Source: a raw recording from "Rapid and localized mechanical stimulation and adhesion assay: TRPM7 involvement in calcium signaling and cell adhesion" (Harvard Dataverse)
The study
The authors vibrate the gel beside human umbilical vein endothelial cells (HUVECs) with a glass probe and record intracellular calcium. One series varies gel coating; the other compares siRNA against the ion channel TRPM7 with non-targeting siRNA.

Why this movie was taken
It is one of many recordings in the siRNA series, not selected for what it shows. Cells received TRPM7 siRNA 2 days earlier (from the file name) and sit on fibronectin-coated 20 kPa polyacrylamide at 37 C. Left: DIC. Right: same field, YPet/ECFP ratio of the Cameleon calcium FRET sensor (higher = more calcium; log scale, blue <=1.5, cyan 2.0, green 2.7, yellow 3.7, red >=5). Brightness follows sensor fluorescence; colour in dim areas is unreliable. 40x widefield, about 0.4 µm per pixel (inferred). 24 unevenly spaced frames: frames 1-6 at 0-150 s, every 30 s; frames 7-12 at 394-427 s, every 6-8 s; then every 30 s to 787 s. The stimulus (about 207 Hz, probe about 6 µm from the cell edge per the paper) falls in the unfilmed gap between frames 6 and 7; probe position is not logged. Smoothed, background-subtracted; no bleach or drift correction.

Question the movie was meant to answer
Does the calcium ratio differ before and after the vibration in a TRPM7 siRNA-treated cell, and if so where and for how long?

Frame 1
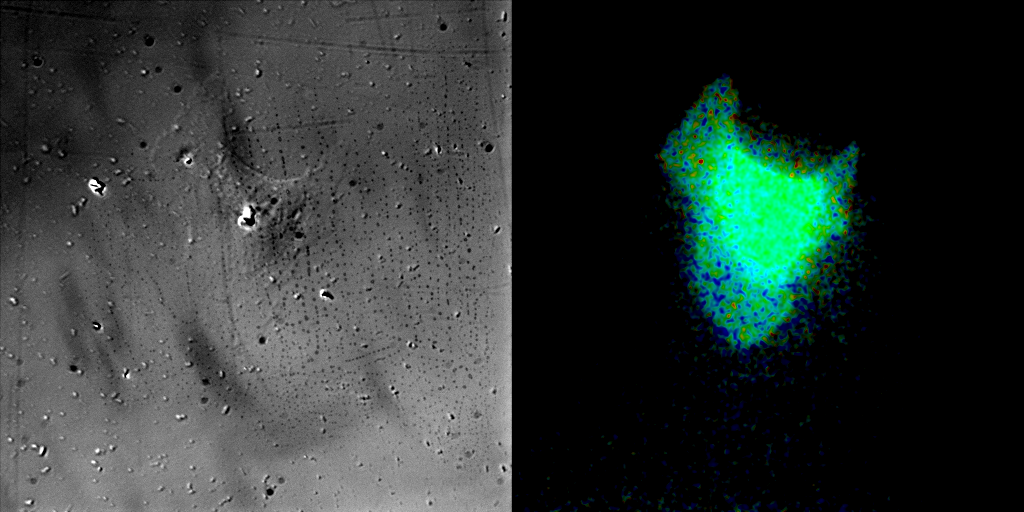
The subject is a single HUVEC, an endothelial cell whose relatives in vessel walls sense flow and stretch, gripping a soft fibronectin-coated gel through integrins. Its edge curves inward between two protrusions, a contour visible in both DIC and sensor signal. In other adherent cells such arcs form where contractile actomyosin pulls on membrane between anchored points, so this cell is probably under tension.

Pumps and exchangers normally keep cytosolic calcium near 100 nM, far below the level outside the cell and in the ER. Opening a membrane channel, or IP3 receptors on the ER, can therefore raise it within seconds. Cameleon reports this when calcium-bound calmodulin wraps its M13 peptide and increases FRET. TRPM7, a calcium- and magnesium-permeable channel fused to a kinase, is one proposed mechanosensitive entry route: in human mesenchymal stem cells, TRPM7 siRNA reduced force-induced calcium entry (PMC4337650). Here siRNA should have reduced the channel, though the movie cannot show how far. Gel vibration will test whether force pulling on the adhesions still raises calcium.

Before stimulation, the thick, sensor-rich cell body holds a fairly even ratio of about 2.1–2.5 (median 2.3), a little lower at the thin lower end (about 2.1), with no broad hotspot or wave front. That fits a resting cell, but one frame cannot exclude slow oscillation. The speckled extremes at the thin margins are noise from sparse sensor, not calcium microdomains.

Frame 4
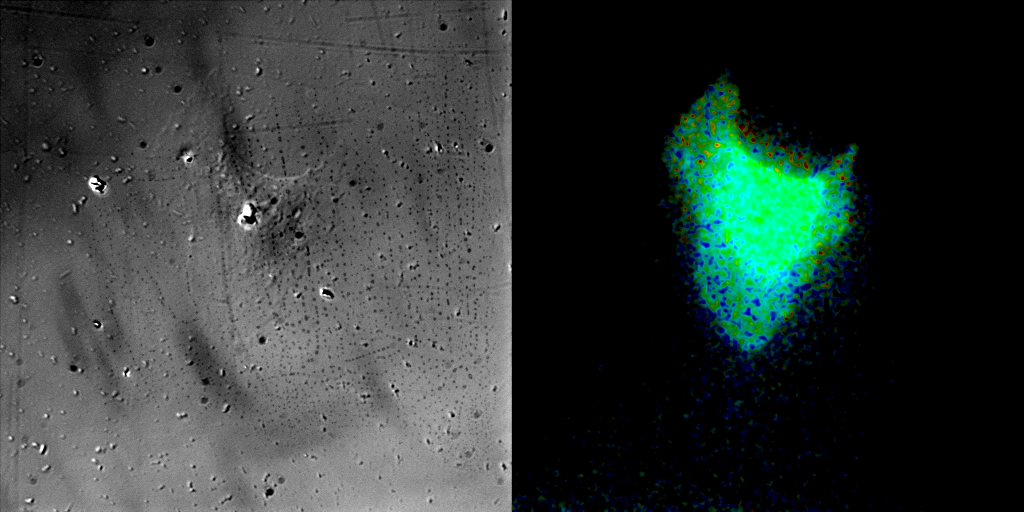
The cell holds its resting calcium steady over these first four samples, about 90 s on the recording schedule. The sensor-rich body stays at a median of 2.3 (about 2.1–2.5) and the lower end near 2.1 throughout, with no sustained rise, travelling front or focus that spreads. Such a plateau is active: in endothelial cells, calcium leaking in from outside and from the ER is continually removed by plasma-membrane and ER pumps, so a flat ratio suggests those fluxes are balanced. This weakens the earlier possibility of a slow, large oscillation, though a spike lasting a few seconds could fall between samples. Whether TRPM7 loss altered this set point cannot be judged without a control cell.

The inward-curved edge and its two protrusions also keep their places, so contractile pull and integrin anchorage are probably near balance. The lower tip creeps outward by only about 2 µm, consistent with slow turnover of a thin margin. This gives a usable baseline for the vibration.

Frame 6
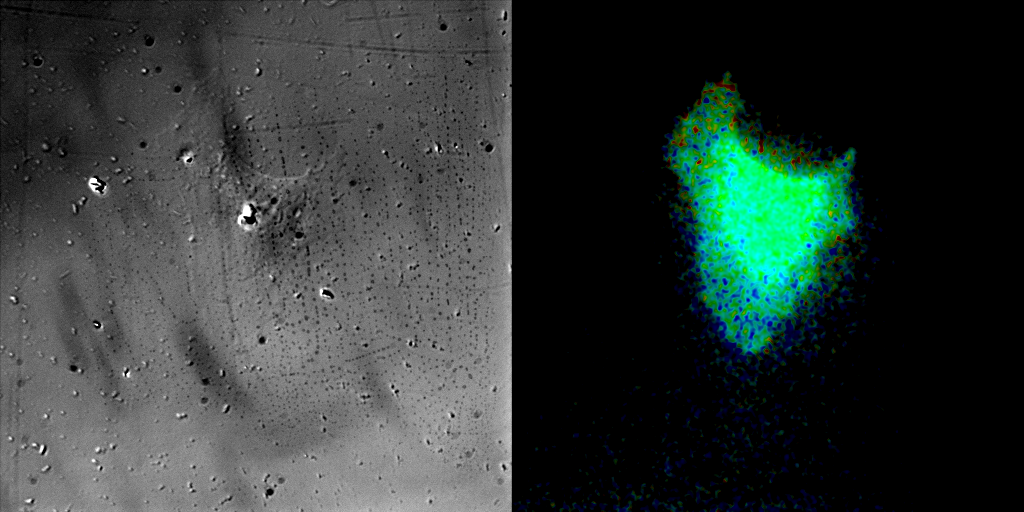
The cell is still at rest, and by the recording schedule this is its last sample before the vibration, at about 150 s. Its sensor-rich body stays at a median ratio of 2.3 (about 2.1–2.5) and its lower end near 2.1, with no wave or spreading hotspot, so calcium entry and removal still appear balanced across all six samples.

High-ratio specks look somewhat denser in the thin upper protrusion. They change position between samples and do not grade into the neighbouring cytoplasm, as calcium spreading from a real entry site probably would. Sparse sensor explains them better, although a very small local signal there would be undetectable.

The curved edge and both protrusions also hold, which suggests that contractile pull and adhesion remain near balance. A clear, coherent change in the body after the gap would stand out from this baseline, but a brief response that recovered before filming resumed would be missed.

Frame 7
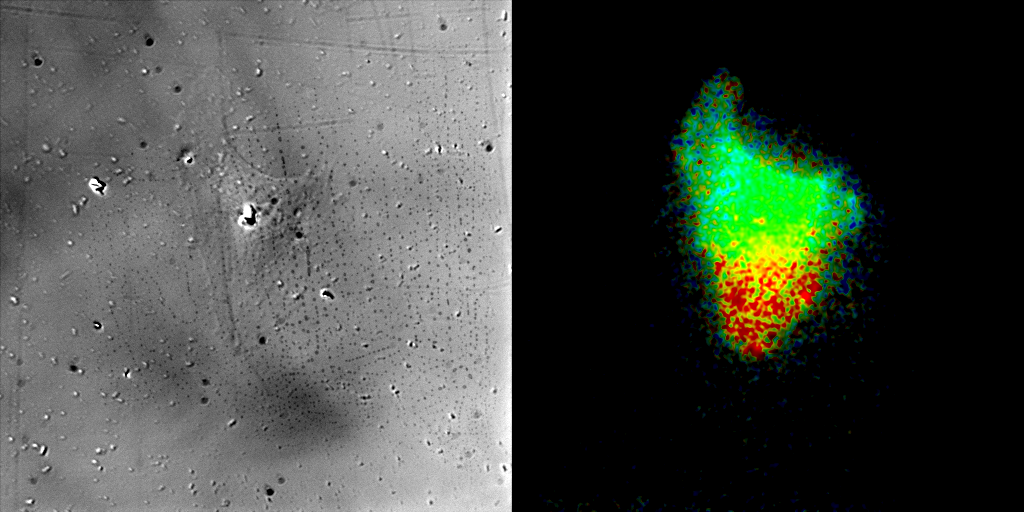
The cell now holds a steep calcium gradient from its lower end. There the ratio has risen from about 2.1 to between 4 and at least 5, the top of the display scale, so the true peak may be higher. It falls through about 3 in mid-body to about 2.6 near the curved edge, still above the resting 2.3; only the thin far margins are close to baseline. This is the first sample after the vibration, about 394 s on the schedule, so the onset went unfilmed. The high ratio is coherent and grades into sensor-rich cytoplasm, unlike the earlier margin specks.

Such a slope means calcium was supplied at that end faster than pumps, buffers and diffusion could level it, either by local entry or by a wave that has only just started. A blurred dark shadow beyond the lower tip is probably the probe, by now lifted, which would put the source nearest the force. In HUVECs on such gels, the response needs extracellular calcium and is reduced by blockers of stretch-activated channels, and ER release through PLC and IP3 then carries it across the cell (PMC3203865). Residual TRPM7, other stretch-sensitive channels, ER release or a membrane leak could all supply it here.

The shorter protrusion has lost its point. Its upper edge has drawn back about 6 µm while the margin just below has moved out about 4 µm, so an anchor there probably let go during the gap.

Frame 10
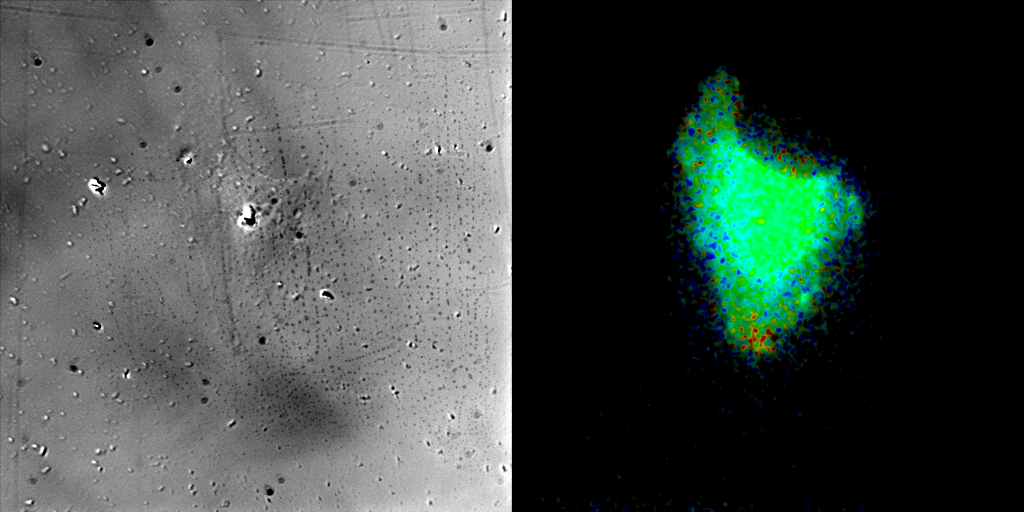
The cell clears its calcium quickly: on the schedule this interval is only about 20 s (394 to about 414 s). In the first 8 s the excess over the lower third of the cell more than halves, and the high zone shrinks back to the lower tip and a strip along the adjoining edge. By 408 s most of that end is near baseline, while the last few micrometres of the tip still form a coherent high patch (ratio about 3.9, then 3.5 at 414 s, against 2.0 at rest).

Retreat toward the tip suggests that the source has closed or weakened, with ER and plasma-membrane pumps, probably helped by mitochondria and diffusion, outpacing entry. The tip clearing last fits either lingering entry there or simply the place where most calcium had accumulated. The body was already slightly raised and falls alongside, from about 2.6–2.9 to under 2.4, so spillover was modest and no regenerative wave crosses the cell in these samples. This makes a wave that had just started at the previous sample unlikely.

The dark shadow persists while the ratio falls, so a fixed background bias cannot explain the transient. The outline changes little, arguing against progressive retraction or a large unsealed tear. The channel responsible remains unknown.

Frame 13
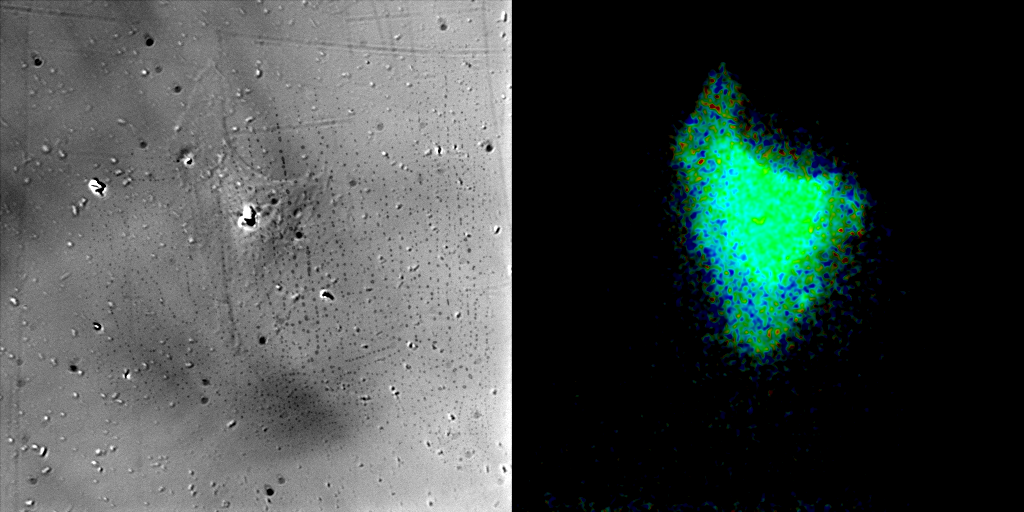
The cell finishes clearing its calcium. On the schedule, the tip loses its remaining high ratio between 414 and 421 s and stays near baseline through 457 s. The body is back at a median of 2.3, the same as before the vibration, and the lower end at about 2.1.

The visible decline therefore took 20–27 s, receding toward the end where it was strongest. That fits a local source that shut off, with pumps removing the remainder. A lasting membrane leak would probably have kept the tip high. No second spike or wave appears, so any ER contribution did not become regenerative.

The upper protrusion changes from a blunt end at 427 s to a pointed one at 457 s, in both the sensor signal and a crisp DIC ridge. The gel texture stays equally sharp, so this is probably real reshaping rather than focus. The shoulder of the blunted shorter protrusion lies about 3–4 µm farther back than when filming resumed, so contractile pull there may still be winning over adhesion. The lower end holds, so anchorage there appears to have survived.

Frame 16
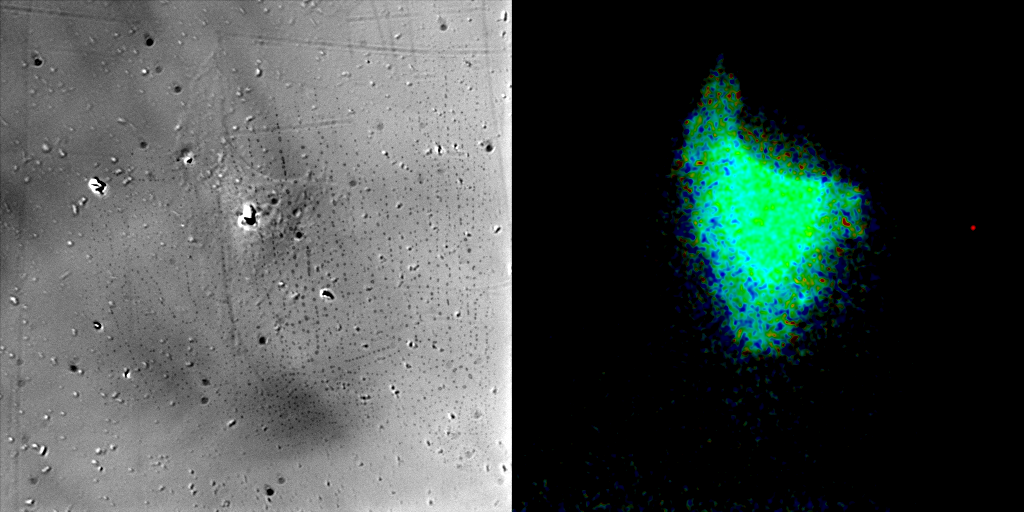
The cell has returned to its resting state and stays there: on the schedule (about 457 to 547 s) the body holds at a median of 2.3, as before the vibration, and the lower end shows only the changing specks expected from sparse sensor. Two minutes after the transient cleared, calcium has neither risen again nor begun to oscillate, so leak and removal are probably balanced again.

One tiny patch in the mid-body stays slightly high (about 2.8 against 2.3 around it) at a fixed position. It lies beside the cell's one strongly refractile body in DIC and never spreads, so a local sensor, optical or organelle effect is more likely than repeated calcium release.

The upper protrusion narrows as its outer flank draws in by about 3 µm, while its tip moves about 3 µm farther out in DIC. Gel texture stays sharp, so focus is an unlikely explanation; the cell is probably extending a thin process as the wider sheet behind it withdraws. The curved edge persists but its end at the shorter protrusion keeps receding slowly, so tension there probably still exceeds adhesion.

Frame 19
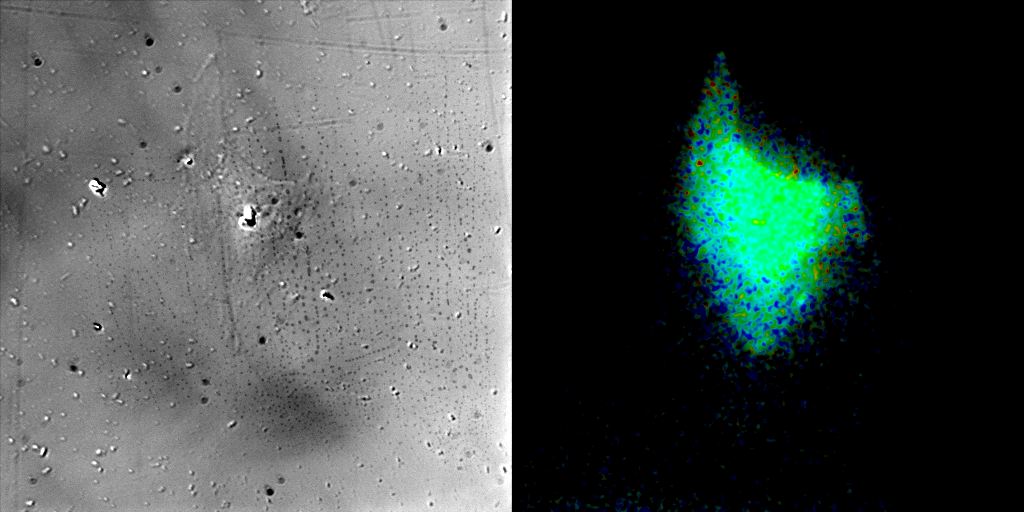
The cell keeps its calcium at rest, with no second response from about 547 to 637 s on the schedule. The body stays at a median of 2.3 and the lower end, where the transient was strongest, shows only changing specks. About three and a half minutes after clearance, entry and removal therefore still look balanced, with no sign of delayed ER release or oscillation. The body shows no slow decline, so neither falling calcium nor sensor bleaching is shifting the ratio measurably.

The tiny mid-body patch stays slightly high at the same place in every sample. Such steadiness without spread fits a fixed organelle, sensor or optical effect better than calcium release. A short high streak at the curved edge in the last sample is no stronger than the specks seen there at rest, so noise is likely.

The upper protrusion's tip, marked by a bright DIC ridge, has nearly stopped advancing, but its outer flank draws in by another 2 µm or so. The protrusion is therefore still tapering, mainly by withdrawal of its side. The curved edge continues to flatten slightly at the shorter protrusion while the rest of it holds, consistent with mostly maintained anchorage.

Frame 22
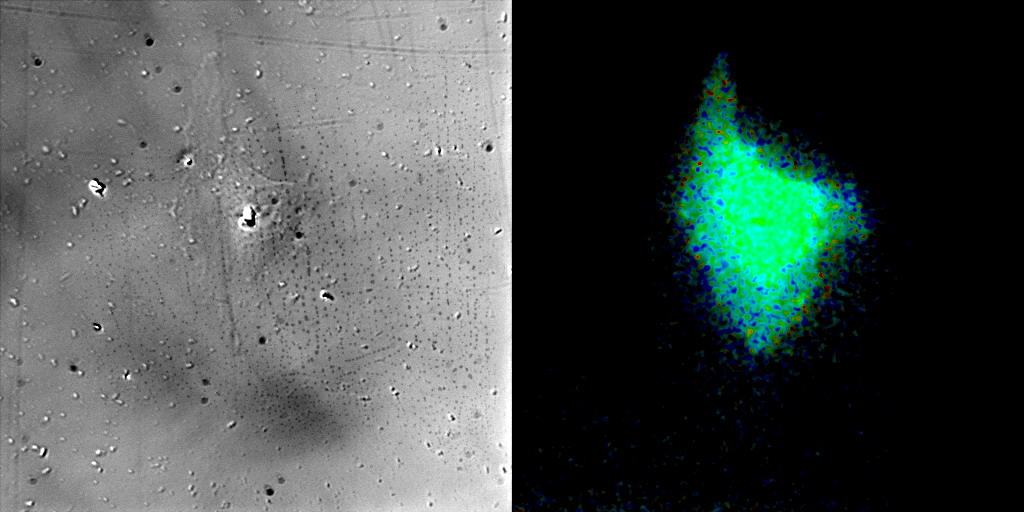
The cell stays at rest from about 637 to 727 s on the schedule, with body calcium at a median ratio of 2.3 and only shifting specks at the lower end. Five minutes after the transient cleared, entry and removal still look balanced. Because the cell was not vibrated again, this quiet does not show whether its mechanosensitive pathway could respond a second time.

The high streak at the curved edge recurs near the same place in the next two samples, then shrinks to small specks. It never grades into the body, and specks covered about as much of this edge at times before the vibration, so sparse sensor at a thin margin remains likelier than calcium entry, though a tiny local signal is possible. The fixed mid-body patch persists almost unchanged.

The margin opposite the shorter protrusion moves out by about 1–2 µm and gains curled bright ridges in DIC, probably a small ruffle or lamellipodium. The upper protrusion keeps narrowing slightly. The curved edge and lower end hold, suggesting that most anchorage persists.

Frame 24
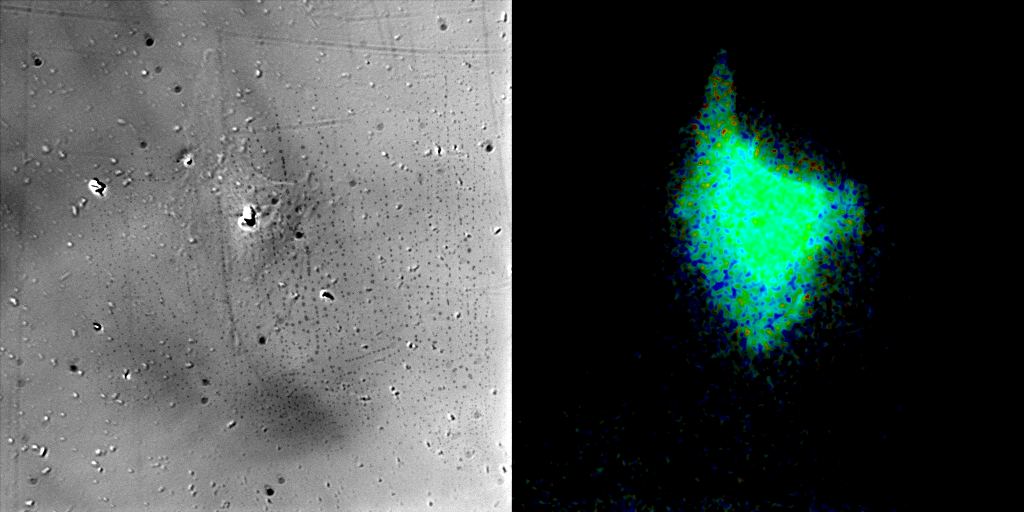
The cell ends the recording at rest: from about 727 to 787 s on the schedule its body stays at a median ratio of 2.3, the same as before the vibration, and the lower end shows only shifting specks. Calcium has now stayed near baseline for about six minutes after clearing, so whatever raised it left no lasting leak or oscillation that this sampling could detect.

Over the whole movie, the ratio did differ after the vibration, strongly at the lower end and slightly in the body, and was back near baseline within 27 s of filming resuming. The true duration and peak are unknown because the onset went unfilmed and the brightest part reached the top of the display scale. A response in this siRNA-treated cell suggests that full TRPM7 levels are not essential for it, but residual TRPM7 could contribute, and one cell without a control cannot show whether the response was reduced.

Small high specks return along the curved edge without spreading inward, still most like sparse-sensor noise. The upper protrusion ends as a thin, slightly hooked process, still narrowing, while the cell's overall anchorage holds.

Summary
In endothelial cells, force on the membrane or integrin adhesions can let calcium in or release it from the ER, and pumps then remove it. This HUVEC rested at a body ratio of about 2.3 from 0 to 150 s (schedule times; the labels assume even spacing), and about 2.1 at its lower end. At 394 s, the first sample after the vibration, the lower end read from 4 to at least 5, the display limit, grading to about 2.6 near the curved edge. The high zone shrank toward the lower tip and was gone by 421 s; the small rise in the body faded alongside. Spillover was modest and no regenerative wave was seen. Calcium then stayed at rest, at its original level, until 787 s.

The cell's shape changed too. Across the gap the shorter protrusion lost its point, and its shoulder went on receding for several minutes, flattening the arc. The upper protrusion narrowed and its tip moved outward. Most of the cell stayed attached.

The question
Partly answered. Calcium differs after the vibration: frames 1-6 show a steady baseline, frame 7 (394 s) shows a steep rise at the lower end, and frames 8-11 show it receding to baseline by 421 s. Frames 12-24 show no second response. The elevation therefore lasted at least 20 s on film, but onset, peak and total duration are unknown. The vibration probably caused it, since the baseline was quiet and the rise was strongest next to the probable probe shadow, but a spontaneous event or the probe's contact remains possible. This cell cannot show what TRPM7 contributes: knockdown was not measured here and residual channel may remain. In two recordings of cells given non-targeting siRNA in the same series, the rise reached the far end and took one to three minutes to fade, so this cell's response is more confined and briefer. Yet another TRPM7-siRNA cell responded strongly, lit a second focus at its far end and took minutes to recover. A few cells cannot separate knockdown from cell-to-cell variation.

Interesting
First, calcium stayed steeply graded and withdrew toward the tip. The farthest third of the cell rose by only about a tenth as much as the nearest, which earlier HUVEC work on vibrated gels would class as a local response. There, 80% of untreated cells responded globally, and blocking PLC or emptying the ER left mostly local responses (PMC3203865). Local entry with little ER amplification is therefore a good guess here. I am confident in the pattern, less so in the mechanism, because an earlier wave could have been missed. Film throughout stimulation, and compare local and global fractions in knockdown cells with and without ER depletion.

Second, the shorter protrusion blunted across the gap and did not recover, although it lies away from the calcium-rich lower end. Its anchor may have released under contractile or applied pull. The change is clear in both DIC and sensor signal; its cause is not. Image labelled paxillin and gel beads, with and without a ROCK inhibitor or vibration.

Third, the upper protrusion tapered: its tip moved roughly 5 µm outward from 427 to 787 s, mostly before 577 s, while its outer flank drew in by about 7 µm. Gel texture stayed sharp, so focus is an unlikely explanation. Directed extension with withdrawal of the side is likely, but a link to the vibration is unproven. Test with a membrane label and unstimulated cells.

